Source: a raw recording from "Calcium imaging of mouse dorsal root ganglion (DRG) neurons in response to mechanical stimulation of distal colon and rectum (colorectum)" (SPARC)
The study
The authors image dorsal root ganglia (DRGs, T12 to S1) still connected to the mouse colorectum, kept ex vivo in warm Krebs solution, to characterise how colorectal sensory neurons respond to mechanical and chemical stimuli and where they lie.

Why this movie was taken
It is one of many recordings made to survey responses ganglion by ganglion; nobody chose it for what it shows. It films the L5 ganglion of mouse 20201008 (saline group). VGLUT2 sensory neurons express GCaMP6f (brighter when calcium rises). The file name indicates graded colorectal distension, 15 to 60 mmHg; onset times are not recorded. Only a small share of the neurons serve the colon. Widefield. Left: fluorescence as deposited, reduced in size. Right: same field, aligned, each spot's rise over baseline relative to its surroundings (black none, white 7%), lightly smoothed in space and time; it hides whole-field changes, and focus shifts, movement or debris can light it up; rings or crescents when tissue shifts are probably dust. 175 frames, one in 7 of 1225, so brief events may be missed. No time stamps (complete recordings of this series last about 30 to 35 s); scale unknown.

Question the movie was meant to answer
Do any neurons in this ganglion change their calcium signal during colorectal distension, and if so which, when and where?

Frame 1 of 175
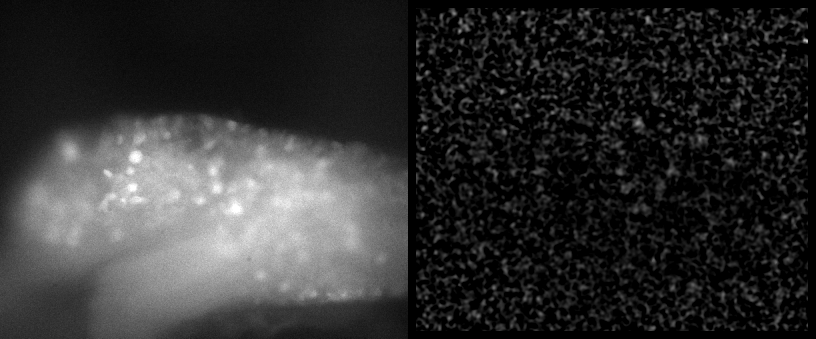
The L5 ganglion holds the cell bodies of sensory neurons whose axons run out to skin, muscle and viscera and back to the spinal cord. When the colorectum is distended, stretch should open mechanosensitive channels in the endings of the few neurons that serve it, and spikes would then travel up the axon and past the ganglion. Where spikes invade the soma, voltage-gated channels admit calcium, which GCaMP6f in VGLUT2 neurons reports as a quick brightening and slower decay. The graded pressure probes which neurons respond and, in principle, at what threshold, although onsets here are unrecorded. In other work, most colonic afferents enter through the thoracolumbar and lumbosacral ganglia, with L5 often a sparse contributor, so few or no responders would be unsurprising.

At present the ganglion appears to be at rest. Round somata stand out along its margins and in a bright cluster toward one end, against a haze of out-of-focus neurons. Their steady brightness probably reflects resting calcium, reporter level and depth, and does not by itself show firing. The rise map carries only grain, as strong over the empty bath as over tissue, and its faint crescents are probably dust, so no neuron is convincingly active yet.

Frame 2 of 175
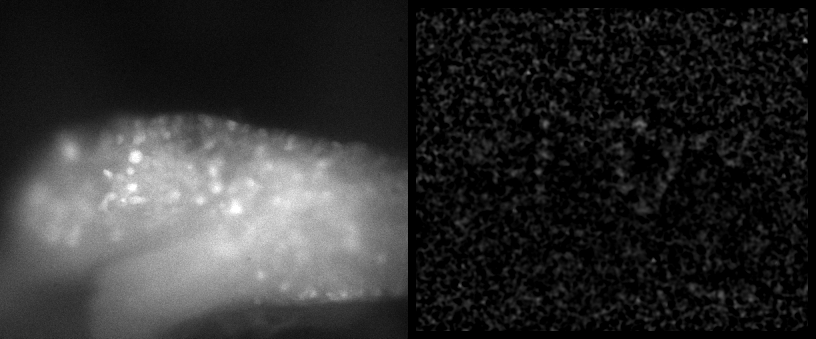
The ganglion stays at rest: over this step of roughly a fifth of a second, no neuron switches on. That is long enough for a spike burst to start lifting GCaMP6f fluorescence in a soma, so a strong response beginning now should at least have begun to show. Instead, the bright somata of the cluster and along the margin keep their brightness, which fits steady resting calcium.

The clearest compact spot in the rise map lies at the ganglion's upper edge, close to a marginal soma, with a weaker one further along the same edge. The clearer one was already there in the previous frame and has hardly grown, so it may be a small baseline offset or slight movement of that edge rather than calcium entry. It is worth following, because a real response would climb and then decay within the soma's outline. The faint curved band deeper in the ganglion does not follow any cell body and is more likely dust or tissue shift.

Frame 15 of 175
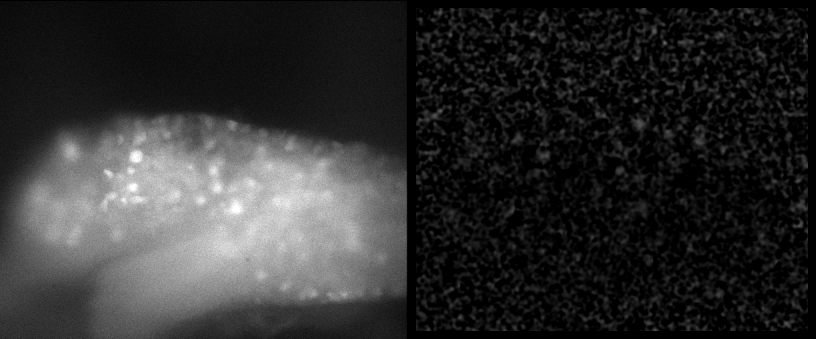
The first mechanical sign of distension probably arrives while the neurons stay silent. About two seconds in, at frame 10, the recorded field slips sideways by roughly a tenth of a soma's width and stays displaced, while the deposited image keeps the somata in place by motion correction. The same slip begins at the same point in two other recordings of this ganglion, so it probably belongs to the stimulus protocol, with the filling colorectum tugging on its nerves. In earlier work with this preparation pressure was stepped through 15, 30, 45 and 60 mmHg, 5 s each [PMC6513768], which would make this the lowest step.

No neuron adds a spike-like climb and decay. The upper-edge soma carries the brightest patch in the map around the slip and is weaker by the end, but it was elevated from the start and only sinks slowly, as a baseline offset at the tissue border would. A similarly faint patch lies over the brightest soma of the cluster, where a tiny shift could produce it. The curved band deeper in the ganglion has faded without tracing any cell.

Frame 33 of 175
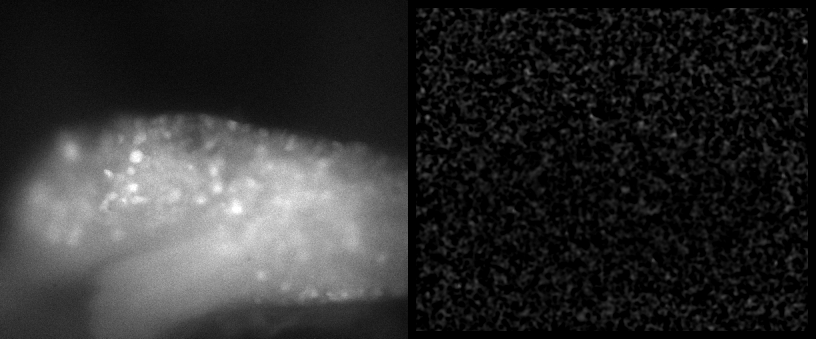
The ganglion sits through what is probably the first and lowest distension step without a detectable response. The sideways displacement is held until frame 31, about four seconds after it began, and the field then springs back within a single step. A hold of that length and so abrupt an end fit a pressure step being released better than bath flow or slow relaxation. Over these three and a half seconds no neuron shows a calcium rise that outlasts the flicker.

The upper-edge soma is still the main repeated candidate. Its spot brightens weakly, fades, returns and is faint again by the end, without following the hold or leaving a clear decay, so a border effect fits at least as well as occasional spikes. The faint patch over the brightest soma of the cluster dwindles rather than climbing.

Silence at a low pressure does not show that L5 lacks colonic afferents: in earlier work the few L5 colorectal neurons found were all of the high-threshold muscular class [PMC6513768]. Weak responses in deeper neurons could also be diluted by out-of-focus haze.

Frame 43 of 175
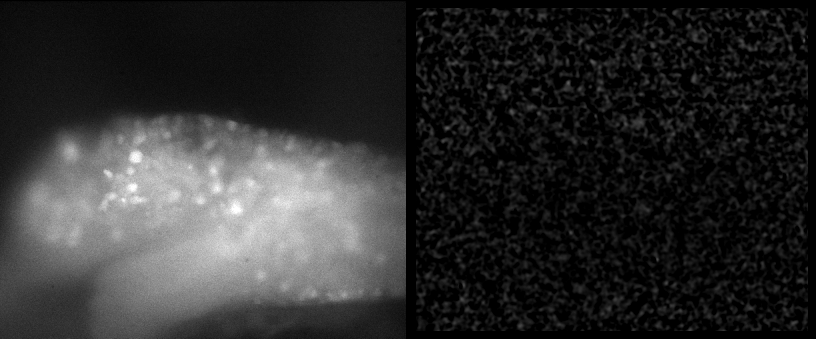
A second, larger pull on the ganglion begins late in this interval, while its neurons stay quiet. After about two seconds back at rest, the recorded field slips sideways again at frame 41 and passes the earlier displacement within two or three frames. The repeat with greater amplitude, again at the same point in other recordings of this ganglion, makes the next distension step, nominally 30 mmHg, the likely cause, although no pressure record confirms it.

No neuron produces a calcium rise that lasts. The bright somata of the cluster and lower margin keep their resting brightness, so any spikes reaching them are too few to load the cytoplasm with detectable calcium.

The upper-edge soma flickers weakly again, now with a second faint spot further along the same margin. Both are lost in the grain by the end, and this flicker is already present before the new slip, so it is no response to it. Brightness drops steeply into the bath at this border, where slight movement is the simpler explanation.

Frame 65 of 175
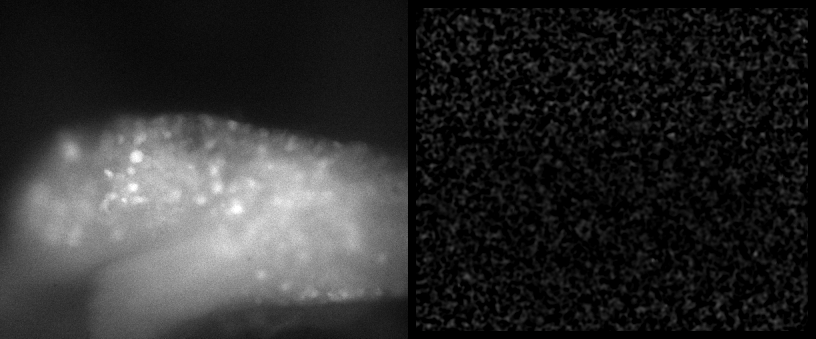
The ganglion is held displaced through what is probably the second distension step and springs back at frame 65, about five seconds after the pull began. No neuron shows a sustained calcium rise during the hold, and the clustered and lower-margin somata keep their brightness, so this pressure does not drive them detectably.

A soma on the upper margin gives the clearest brief signal. About a second after the pull, at frames 45 to 49, a compact spot there brightens by roughly 2% over its surroundings, then has faded by about half a second later and is faintly back at the end. A spike or two during stretch could do this. However, the spot is only about half a soma wide, the signal had been creeping up for seconds beforehand, and it sits where the tissue border is steep, so slight movement remains at least as likely. A soma driven by the held stretch should have fired again before release.

A tiny persistent point lower in the ganglion coincides with a dark speck, so it is probably dust rather than a prolonged response.

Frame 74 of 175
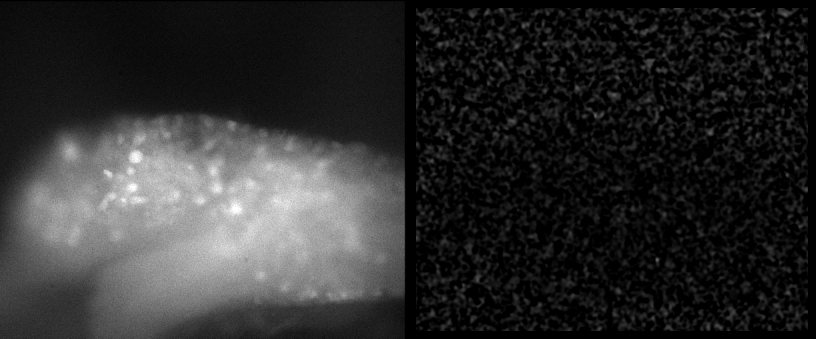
A third and stronger pull reaches the ganglion at the end of this interval, before any neuron responds. The tissue rests for about a second and a half, then at frames 73 and 74 the recorded field jumps sideways in two steps to a displacement about a quarter of a soma's width, larger than either earlier pull. Somata stay in place because the deposited movie has been motion-corrected. Growth from one pull to the next is what rising colorectal pressure should produce as it drags on the nerves, so this is probably the step to nominal 45 mmHg.

No neuron shows a calcium rise above the flicker in the first fraction of a second. The clustered and marginal somata hold their brightness, and the upper-margin soma shows no sustained signal. The strongest brief spots are no brighter than those over the cell-free bath.

The dark speck lower in the ganglion moves with the field edge, and the persistent point follows it, which strengthens the case for dust.

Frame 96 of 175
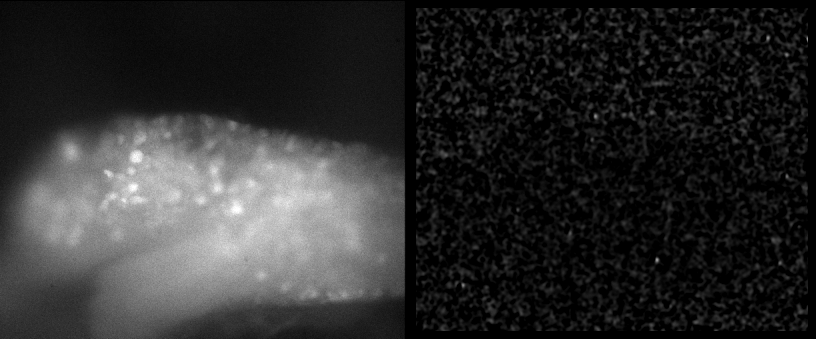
One neuron deep in the ganglion, beyond the bright cluster, now fires what is most simply read as a brief spike or short burst. At frame 84, about two seconds into the third pull, a soma-sized patch brightens by nearly 4% over its surroundings in one sampled step, halves within about 0.4 s and is back at baseline after roughly a second. Calcium entering quickly with the spikes and being cleared more slowly gives this shape. In the same preparation, single spikes usually lift GCaMP6f by more than 3%, with a return over 1 to 2 s [PMC6513768].

Nothing over the cell-free bath matches it in width and time course. A small further slip coincides with the onset, but that displacement persists while the signal decays, so movement alone explains it poorly.

The rise comes while the ganglion is held displaced, probably at a noxious pressure, which suits a high-threshold colonic afferent. A single transient in a hold of several seconds could equally be spontaneous. The other somata stay quiet. The upper-margin signal is now a fixed pinpoint, narrower than a soma, with similar points over the bath, and is probably dust.

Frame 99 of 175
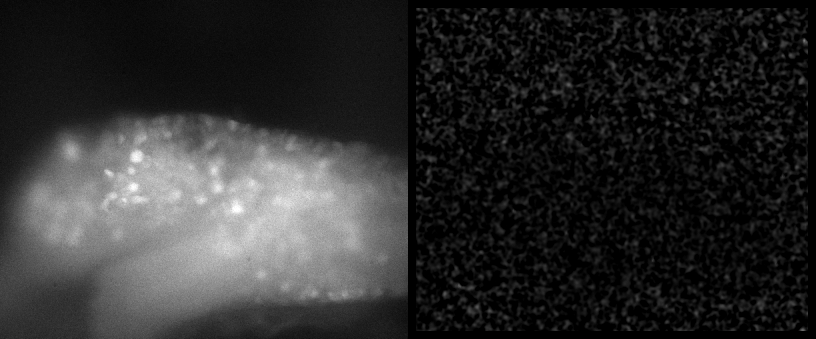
The pull on the ganglion is released, and no neuron fires. At frame 98 the recorded field springs back in one step, about five seconds after the pull began, as expected if a distension step of that length ends and the nerves slacken. No soma answers the release with a calcium rise, the clustered and marginal somata hold their brightness, and the deep neuron that fired about two seconds into the pull stays at baseline.

The pinpoints at the upper margin, lower in the ganglion and over the cell-free bath fade together within two or three frames of the jump. GCaMP6f decay in separate neurons would not be matched so closely by blemishes over empty bath. The slip has lined up fixed dust or camera marks with their baseline places again, which makes the upper-margin pinpoint very unlikely to be neuronal.

The deep neuron's signal behaved differently: it had decayed more than a second before this release, while the displacement was still held.

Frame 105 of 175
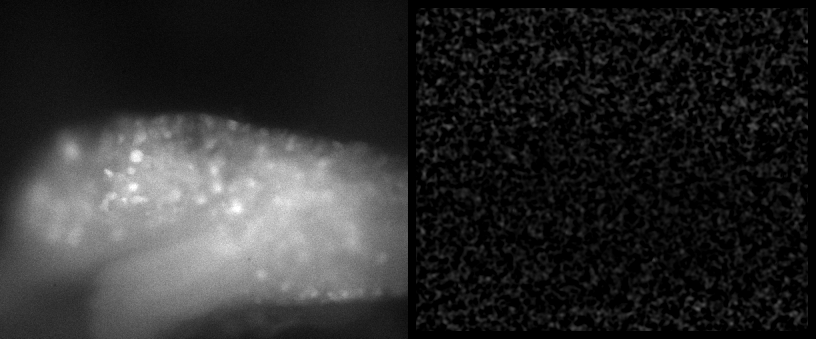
The ganglion rests, undisplaced, for roughly another second, and no neuron shows a calcium rise that outlasts the flicker. This is probably the low-pressure pause between distension steps, so silence is what a mechanosensitive colonic afferent would show. The clustered and marginal somata keep their brightness. The deep neuron that fired once during the last pull also stays silent, which is compatible with a stretch-evoked spike but does not test it.

The upper-margin signal has not come back, as expected if tissue slippage rather than calcium entry produced it. The only compact point to reappear, lower in the ganglion, again sits on the dark speck, is much smaller than a soma and has nearly gone by the end, so it is probably dust.

About 60% of the recording has passed, with three graded pulls on the ganglion and one brief transient. No neuron has fired through a whole pull, so if these are the first three pressure steps, they recruit almost no visible L5 neuron.

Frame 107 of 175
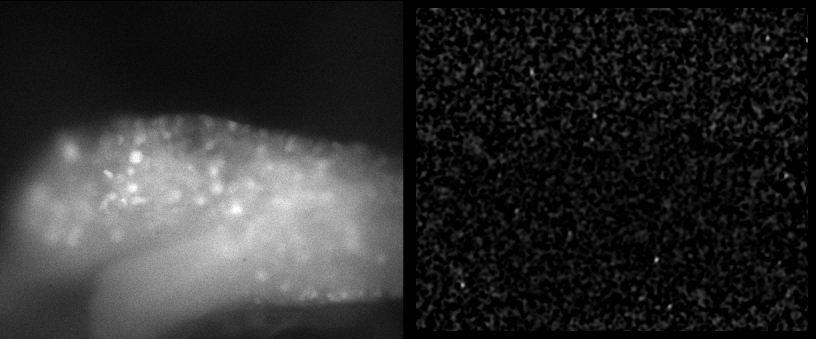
The ganglion is pulled sideways for the fourth time, and harder than before, with no immediate calcium entry in any neuron. The field edge jumps most of the way in one step at frame 106 and settles in the next, heading for a displacement about two-fifths of a soma's width. This continues the graded series and again coincides with the same event in other recordings of this ganglion, so it is probably the onset of the highest step, nominally 60 mmHg. Pinpoints much smaller than somata appear together over tissue and cell-free bath, as fixed dust or camera marks do when the field is displaced.

The one broader change is a faint patch by the large, blurred soma on the upper margin at the end beyond the bright cluster. It appears with the jump and trails past the cell as a streak, so displacement of a steep-edged cell is more likely than spikes. The deep neuron that fired during the third pull does not respond at this onset.

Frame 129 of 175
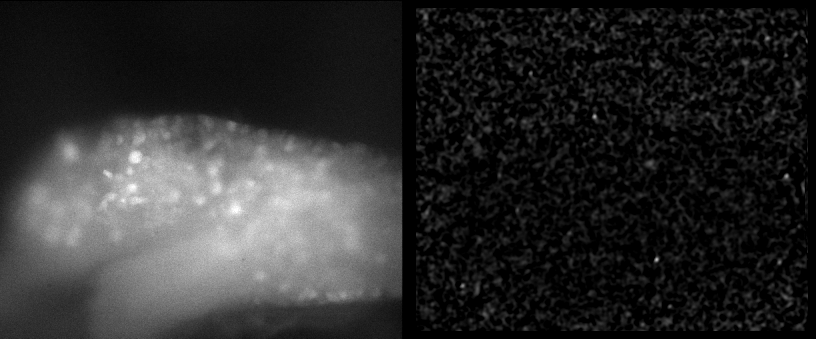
A second deep neuron may be taking up calcium while the ganglion is held at its strongest pull. In the haze beyond the bright cluster, a soma-sized patch emerges around frame 118, some two seconds after the pull began, and holds its place for more than two seconds, still present at the end. It rises about 2% over its surroundings. Repeated spikes in an out-of-focus neuron could do this, each adding calcium before the last load is cleared.

It lies several soma widths from the neuron that fired during the third pull, so it is a different cell, and that first neuron stays silent. Its slow onset is less spike-like. The field is steady through the rise, which argues against sideways movement, but a slow focus change at high displacement remains possible. A delayed, sustained discharge would suit a high-threshold afferent, though most such cells should start nearer the onset.

The patch by the large blurred soma at the ganglion's end stays raised for about as long as the pull is held. Appearing with the jump, it follows position, not firing.

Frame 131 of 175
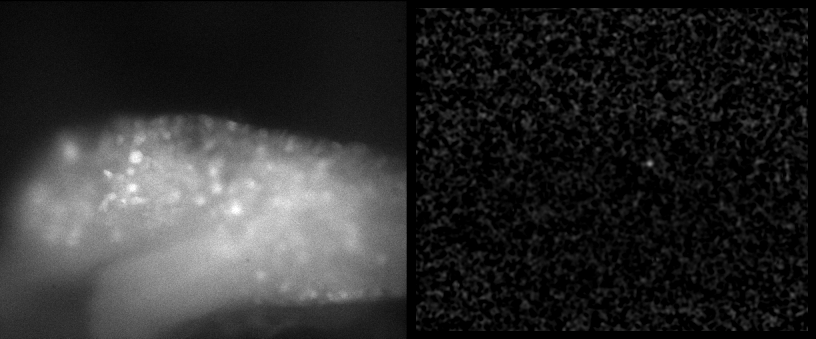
The strongest pull is released and the second deep candidate reaches its peak as the tissue moves. At frame 130 the recorded field slips most of the way back, about five seconds after the pull began, as expected if the highest distension step ends. The dust-like pinpoints fade, while the candidate's soma-sized patch brightens in place and becomes the only compact signal clear of the grain, at roughly 2.5% over its surroundings.

More spikes at the release could do this. However, the patch also tightens from about 7 or 8 to 6 in the same units in which a bright soma measures 11, and sharpening during a slip is what refocusing does. The earlier rise, which came while the field was steady, is therefore better evidence for calcium than this peak.

The other somata hold their brightness, so any response is confined to very few cells, as expected if few L5 neurons serve the colon. A decay within the same outline would strengthen the case.

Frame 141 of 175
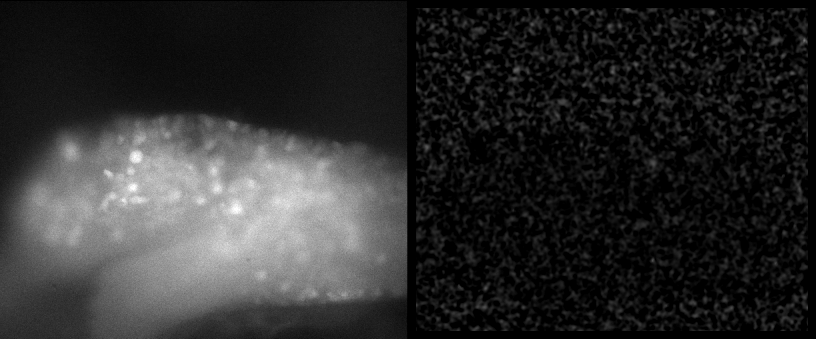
The second deep candidate falls back toward rest after the pull is released. Its patch is about half its peak after 0.4 s and lost in the grain by about 0.8 s. If spikes had loaded that soma, this would be the expected sequel when stretch ends: firing stops and calcium is pumped out or buffered. The speed is plausible, since GCaMP6f in these somata usually returns to baseline within 1 to 2 s after spikes [PMC6513768]. Refocusing as the tissue slipped could give the same fall.

A fainter patch, at about half the peak height, returns to the same spot by frame 137 and is still there at the end. The tissue has not fully returned either, remaining displaced by about a tenth of a soma's width. A few further spikes could account for the patch, but so could a residual focus offset.

The other somata hold their brightness. The lower pinpoint returns midway on its dark speck, out of step with the candidate, so it still looks like dust.

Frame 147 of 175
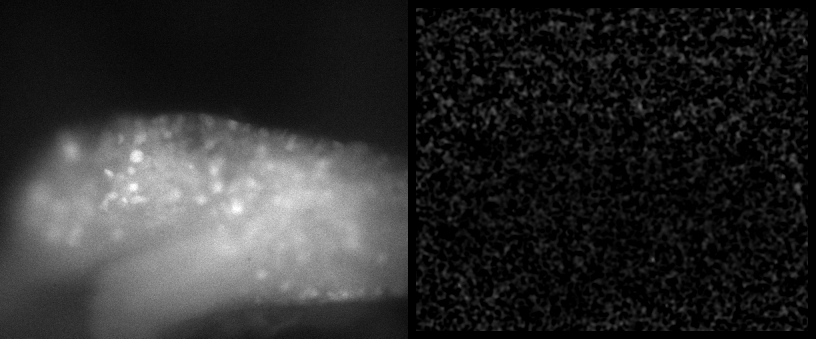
The second deep candidate returns to rest without firing enough to build a second rise. The faint patch over it stays low for about half a second, never climbs, and is lost in the grain by the end. Meanwhile the field completes its return to the resting position at frame 142. The patch outlasts that last slip briefly, so it need not be displacement, but if it was calcium, only a few spikes reached the soma. With the colorectum probably no longer distended, they would be after-discharge or spontaneous firing.

No other neuron takes over: the clustered and marginal somata hold their brightness, and the neuron that fired during the third pull stays silent. The last brief spot near the upper margin lies over the bath just outside the tissue, so it is not a cell, and the lower pinpoint on the dark speck returns as the candidate fades, as dust would.

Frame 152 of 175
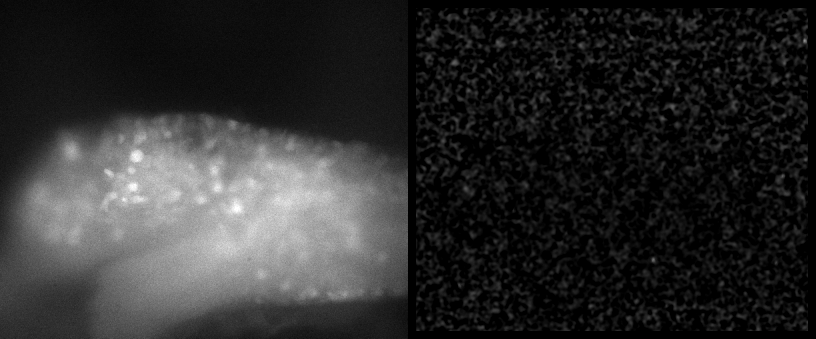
The ganglion stays at rest for about another second, and no neuron shows a calcium rise that outlasts the flicker. Neither deep candidate fires again detectably, and the clustered and marginal somata hold their brightness. The field is back at its resting position apart from a brief twitch, so the colorectum is probably no longer distended and a stretch-driven neuron should indeed be quiet. This silence fits either candidate being mechanosensitive but does not prove it.

The clearest new signal is a pinpoint far out over the cell-free bath, which appears and then persists without decay. No neuron lies there, and it fits a dust or camera mark, like the lower pinpoint on its dark speck. A faint patch over the blurred somata at the ganglion's end, outside the cluster, stands out only in the last frame. It is hardly above the grain, and would have to climb within a soma before spikes became a reasonable explanation.

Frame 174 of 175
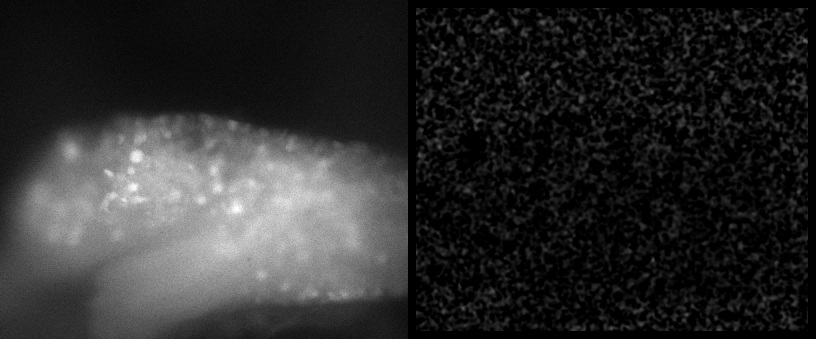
The ganglion stays at rest for about another four seconds, and no neuron shows a calcium rise that builds or lasts. The faint patch over the blurred somata at its end has gone within a second, so it was probably noise rather than the start of firing. Both deep candidates stay silent, and the clustered and marginal somata hold their brightness relative to the tissue around them. The field only jitters slightly about its resting position, with no fifth sustained pull, so this is probably a recovery period after distension.

The one recurring change is a loss: around the large blurred soma on the upper margin, the rise map empties even of grain. That cell has probably slipped slightly below its baseline relative to its surroundings. Bleaching or a small focus shift explains this more simply than falling calcium, and it argues against firing there.

Recovery without renewed activity is what the few candidate neurons should show if stretch drove them, but neither fired often enough for this to be a strong test.

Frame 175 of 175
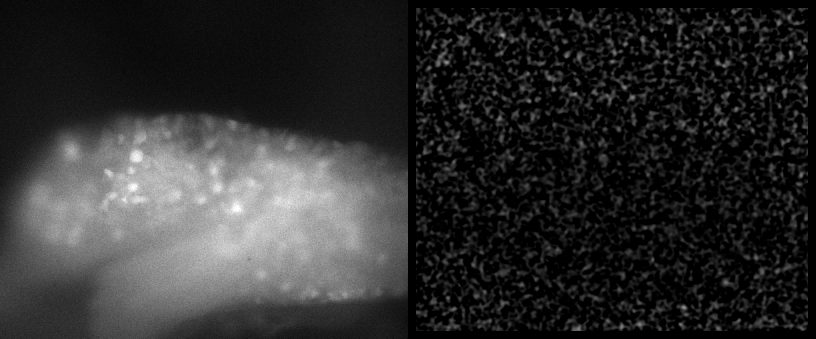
The ganglion ends the recording at rest: in the last 0.2 s no neuron takes up detectable calcium. Grain in the rise map strengthens everywhere, bath included, probably because temporal smoothing has fewer frames to average at the end, so it does not mean cells are firing. The empty patch around the large blurred soma on the upper margin shrinks as grain fills part of it, so that deficit is small and gives no reason to infer falling calcium.

Across the movie, the ganglion was pulled sideways four times, each harder than the last and held for four to five seconds, which probably marks the four distension steps. One deep neuron fired a clear, brief transient during the third pull. A second, fainter neuron may have taken up calcium late in the fourth, but its peak came as the tissue slipped back. Neither fired at both of the two strongest pulls, so neither is a proven colonic afferent. The near silence of the rest fits the sparse colonic innervation of L5, though haze and events missed between sampled frames could hide weaker responses.

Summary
L5 sensory neurons send one axon branch to the periphery and another to the spinal cord. Stretch of a colorectal ending should trigger spikes. If these invade the soma, calcium enters and GCaMP6f brightens, then dims as calcium is cleared. Times assume about 0.2 s per frame.

The ganglion was pulled sideways four times, at frames 10 to 31, 41 to 64, 73 to 97 and 106 to 129. Each pull was held for four to five seconds and was larger than the last, growing from about a tenth to two-fifths of a soma's width. Two other recordings of this ganglion show the same pulls at nearly the same frames. They probably mark the 15, 30, 45 and 60 mmHg steps, each 5 s in earlier work with this preparation [PMC6513768].

Almost every neuron stayed at rest. The clustered and marginal somata kept steady brightness relative to their surroundings. One deep neuron beyond the bright cluster jumped by nearly 4% at frame 84 and was back at baseline about a second later. Another, several soma widths away, rose slowly by about 2% from frame 118, peaked at 131 and was lost by 135, with a fainter return from 137 to about 145. Pinpoints that came and went with the pulls, over tissue and bath alike, were dust or camera marks.

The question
Probably yes, for one neuron and possibly a second. The deep neuron at frame 84 shows the fast rise and slower decay expected of a spike or short burst, about two seconds into the third pull. Its decay while the displacement was held makes a movement artefact unlikely. I am fairly confident that it is calcium, and much less confident that distension caused it: it fired once and not at the fourth, stronger pull. The neuron rising from frame 118 is weaker evidence, because its onset was slow and its peak at 131 came as the tissue slipped back and the patch sharpened.

No visible neuron answered the first two pulls convincingly. A small, narrow marginal signal at frames 45 to 49 is better explained by movement at the tissue border. The step times are inferred from tissue movement, not from a pressure record. Sparse colonic innervation of L5 is a likely reason for so few responders, but haze over deep cells and unsampled brief events remain possible.

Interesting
1. The ganglion's own movement may serve as a stimulus record. The four graded, reproducible pulls suggest that pressure in the colorectum is transmitted along its nerves. I am confident of the timing and fairly confident of the cause. Registration offsets compared with a pressure log, then repeated with the nerve slackened, would test this.

2. The neuron at frame 84 may be a rare L5 high-threshold afferent. In earlier work only 7 of 791 colorectal afferents lay in L5, all high-threshold muscular [PMC6513768]. Spontaneous firing is the main alternative: in another recording of this ganglion one neuron was already bright before the first pull and another fired well after the last. Repeated distensions at the same focus would show whether this cell follows the third and fourth steps.

3. The slow riser from frame 118 could be a delayed, sustained discharge or a focus change under strong displacement. Confidence is low. All 1225 frames, or confocal or two-photon imaging with a calcium-independent co-label, would separate the two.

4. Both candidates sat in dim haze, while the brightest somata showed no detectable activity. Resting brightness may reflect reporter level, calcium, health or depth rather than readiness to fire. Brief high potassium would test whether bright and dim cells can respond.

